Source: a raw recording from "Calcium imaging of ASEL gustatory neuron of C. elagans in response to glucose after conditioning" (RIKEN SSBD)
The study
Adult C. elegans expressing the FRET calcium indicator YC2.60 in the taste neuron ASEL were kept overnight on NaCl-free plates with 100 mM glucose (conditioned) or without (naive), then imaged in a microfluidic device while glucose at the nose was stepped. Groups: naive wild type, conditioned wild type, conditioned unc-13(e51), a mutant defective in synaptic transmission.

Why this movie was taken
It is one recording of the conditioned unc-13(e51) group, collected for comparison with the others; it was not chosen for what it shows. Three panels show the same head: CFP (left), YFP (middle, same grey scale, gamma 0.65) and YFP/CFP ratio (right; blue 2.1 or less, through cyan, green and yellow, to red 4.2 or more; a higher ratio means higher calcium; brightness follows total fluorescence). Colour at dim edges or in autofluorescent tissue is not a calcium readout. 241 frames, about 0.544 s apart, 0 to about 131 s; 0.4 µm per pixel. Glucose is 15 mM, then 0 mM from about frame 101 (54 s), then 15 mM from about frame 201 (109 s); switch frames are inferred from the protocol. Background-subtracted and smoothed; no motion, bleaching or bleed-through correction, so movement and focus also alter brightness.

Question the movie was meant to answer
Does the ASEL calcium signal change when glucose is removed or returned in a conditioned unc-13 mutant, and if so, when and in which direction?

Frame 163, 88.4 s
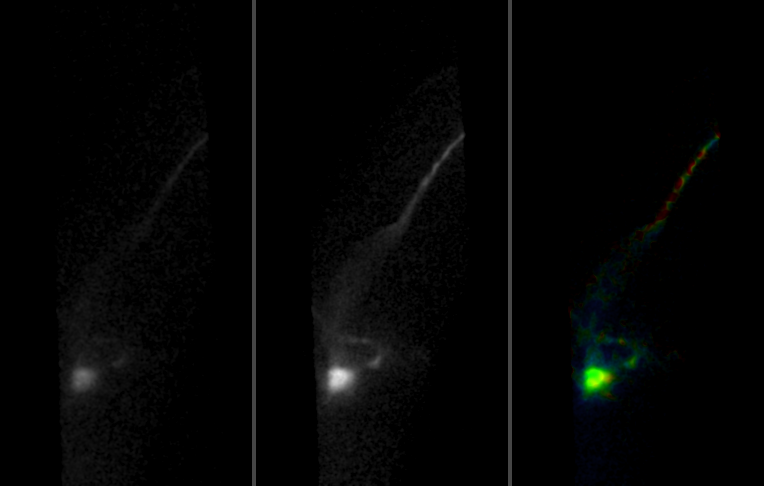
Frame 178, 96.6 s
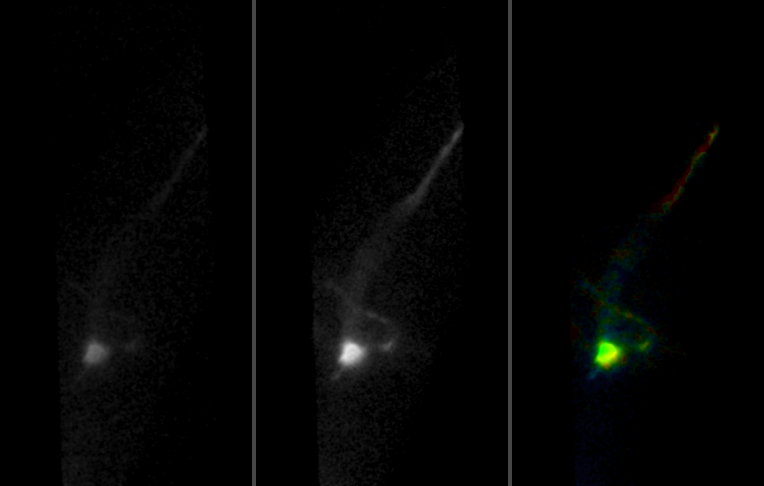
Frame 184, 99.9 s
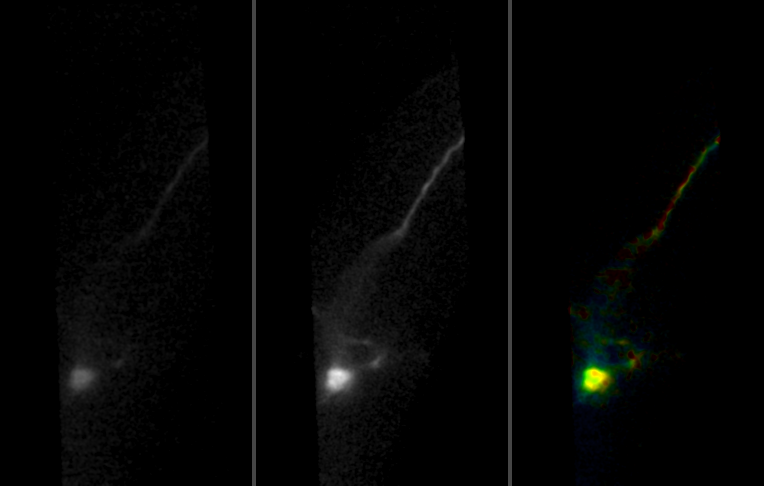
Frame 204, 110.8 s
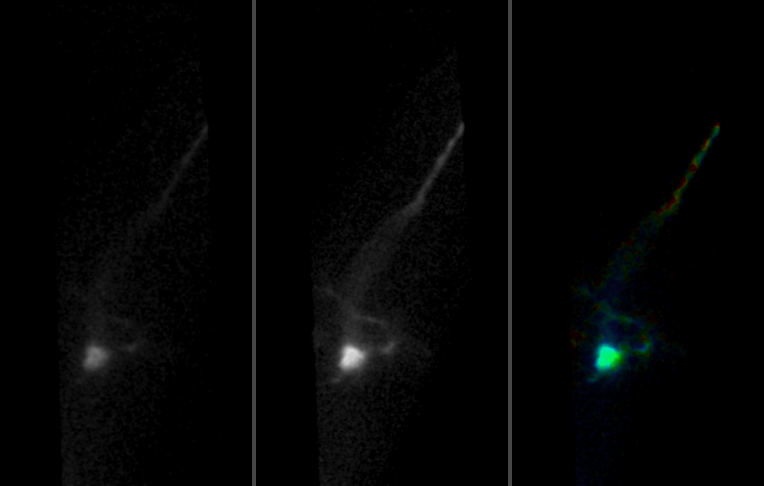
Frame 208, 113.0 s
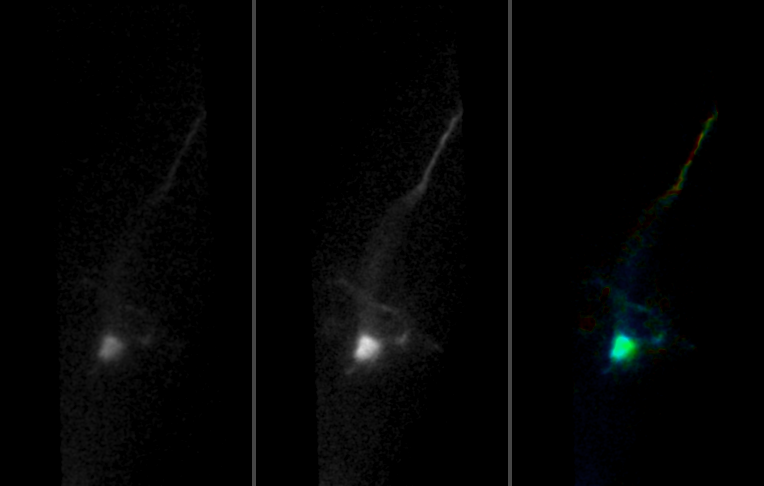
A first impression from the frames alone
Late calcium swings track head position: high when the soma is pulled back, low when it moves toward the nose. Seen (by eye): from about 88 s nearly every swing pairs with soma position. Soma back at 88-93 s (mid to high ratio), forward at 97-98 s (dip), back at 100-105 s (high), forward at 110.8-113 s (low), back at 114.6-115.7 s (rebound), further back at 120.6-123.4 s (high), forward at 128.3-131 s (lowest). The notes treat each shift as a separate nuisance and never test the relation. It does not hold earlier: ratio is high at 7-22 s and 74.8-81.9 s with the soma forward, and low at 44.2 s with it far back. A fixed position artefact should act throughout. At 107-109.2 s the ratio falls before the soma moves, and CFP and YFP move oppositely. Inference: late in the recording ASEL may share a drive with head or neck muscle, receive mechanical or proprioceptive input, or help drive muscle by a route needing little UNC-13. Focus, roll or background change could still contribute, because the dendrite sharpens when the soma is back.

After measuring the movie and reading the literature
Late calcium signal tracks head movement, one worm
In the last third of one of six recordings examined, a taste neuron's calcium ratio rose when the worm's head was pulled back and fell when it slid forward, but this was absent earlier in the same worm and in the other five, and coincidence or optical effects have not been excluded.

The test that would decide this, a calcium-insensitive FRET strain moving in the same way with the nose in view, cannot be run on these data. The replication test that could be run came out negative: 0 of 5 other movies.

ASEL is a taste neuron that raises its calcium when glucose falls (PMC10503759). The first reader noticed that late in one conditioned unc-13(e51) recording the FRET ratio seemed to follow the head. Tracking every frame shows the pattern: detrended correlation 0.82 in frames 163-241, against -0.06 and 0.08 in the two earlier epochs. It holds before and after glucose return (0.79, 0.87), with different masks and after removing a focus index (0.80). Three of 3 late retractions preceded a rise and 5 of 6 late advances a fall. But the traces are slow, with only 5-10 effective independent samples.

Several details change. The nose is outside the field, so this is position in the camera field. The window starts just after a counter-example at 83-87 s; with frames 140-197 r is 0.15. Over the whole movie, 4 of 8 retractions gave no rise, though the ratio was near its ceiling. The fall at 107-109 s begins while the soma moves back and fits glucose return. From 121 to 126 s the ratio decays while the soma stays back.

Is the late signal calcium? Clean swings put about two thirds of the log change in CFP; late swings are more CFP-weighted and the position-linked part is all CFP. That fits either a CFP-selective optical or processing effect, or FRET plus dimming. I first counted the distal dendrite as decoupled (0.18), but a soma-anchored dendrite region follows the soma at 0.53 and 0.77, so I withdraw most of that. Focus tracked position in frames 80-157 too, without ratio coupling, which argues against focus alone. A fixed position map is excluded.

Replication is weak in both directions: no other unc-13 animal moved much late, and the one wild type that did shows the opposite sign (-0.59).

My reading: coincidence of ongoing ASEL activity and the glucose response with slow head excursions (38%), then optics (22%) and retraction changing what the nose senses (22%); shared drive, proprioception or ASEL output to muscle about 8%. Seen: a one-animal, one-epoch correlation. Untested: its cause. The nearest opened paper, PMC6325537, ties RIA calcium to head bends with a motion-artefact control; no such control exists here.

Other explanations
(a) Retraction changes what the nose feels (flow, pressure, glucose stream), so ASEL responds to a self-made stimulus: about 22%. For: rises after the retraction at 43 s and 3 of 3 late ones; best lag of ratio 0-0.5 s; rises at 61-82 s could be hidden by the ceiling. Against: frames 163-197 are in 0 mM glucose and still r 0.79, so glucose alone cannot do it; the nose is not in view.
(b) Shared motor drive, proprioceptive input, or ASEL driving muscle by a route needing little UNC-13: about 8%. For: tight late timing. Against: absent earlier, not repeated, opposite sign in wild type; ratio follows or coincides with movement, and in frames 211-241 the lag is too flat to rank (0.77, 0.82, 0.81 at -1, 0, +1 frames).
(c) Fixed position map (vignetting, edge, registration): under 5%. At p 2-6 um the median ratio is 3.87 in frames 101-162 and 2.97 in 201-241; CFP and YFP field edges agree (60, 61 px) and the half away from the edge gives 0.82.
(d) Background or autofluorescence mixing: under 5%. Tissue r 0.08; background-subtracted r 0.84.
The small remainder is unassigned.

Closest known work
Nearest: PMC6325537 (opened passages). RIA interneuron axonal calcium correlates with head bends in a chip, with motion artefact excluded by gar-3 mutants and scopolamine. Same: calcium tied to head movement in a restrained worm. Differs: an interneuron, dorsal/ventral bending, controls present. Left as new here: only a one-animal, one-epoch correlation between ASEL ratio and axial head position in unc-13, without such a control.
PMC10503759 (opened passages): same cell and design; ASEL rises on glucose decrease in wild type and unc-13; no movement relation.
PMC6401061 (opened passages): ASEL all-or-none EGL-19-dependent depolarisation; cites ASE transients in unc-13 and unc-31; no movement.
PMC4577979 (opened passages): ASEL driven by AWC peptides via unc-31, unc-13 not needed; an UNC-13-independent route, for odour.
PMC8429449 (opened passages): ASER and ASH responses in unc-13(e51); no movement link in passages read.
PMC12637446 (opened passages): head-fixed chip with behaviour; notes motion artefacts and restraint effects.
PMC8139836 (abstract only): motor-state corollary discharge in AIY.
PMC6010301 (abstract only): SMDD proprioception via TRPC channels.

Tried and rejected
Tests needed that cannot be run here: a calcium-insensitive FRET strain under the same motion, levamisole or muscle silencing, the nose in view, raw unprocessed frames, and another unc-13 animal that moves as much late.
Tried: fixed position map, rejected. Mask, edge, halves, background: relation survives. Focus index: relation survives. Autofluorescence: no tracking. Speed: r -0.04 over the movie. Event-triggered over the whole movie: not significant. Common-mode brightness, sharpness, background and area regressed out together: partial r 0.44, but these covariates depend on position. Fixed-column dendrite decoupling, which I first took as evidence for optics: mostly withdrawn after the soma-anchored test.
Processing: these are 8-bit, gamma-coded, background-subtracted, smoothed, single-plane wide-field panels. Per-frame background subtraction or out-of-plane motion could shift CFP, the dimmer channel, more than YFP; this is not excluded. YFP display clipping is at most 4% of the soma mask here, 10% in WT_6, so WT_6's negative r may be partly optical (its Y and C rise together, r 0.86 in frames 163-200).

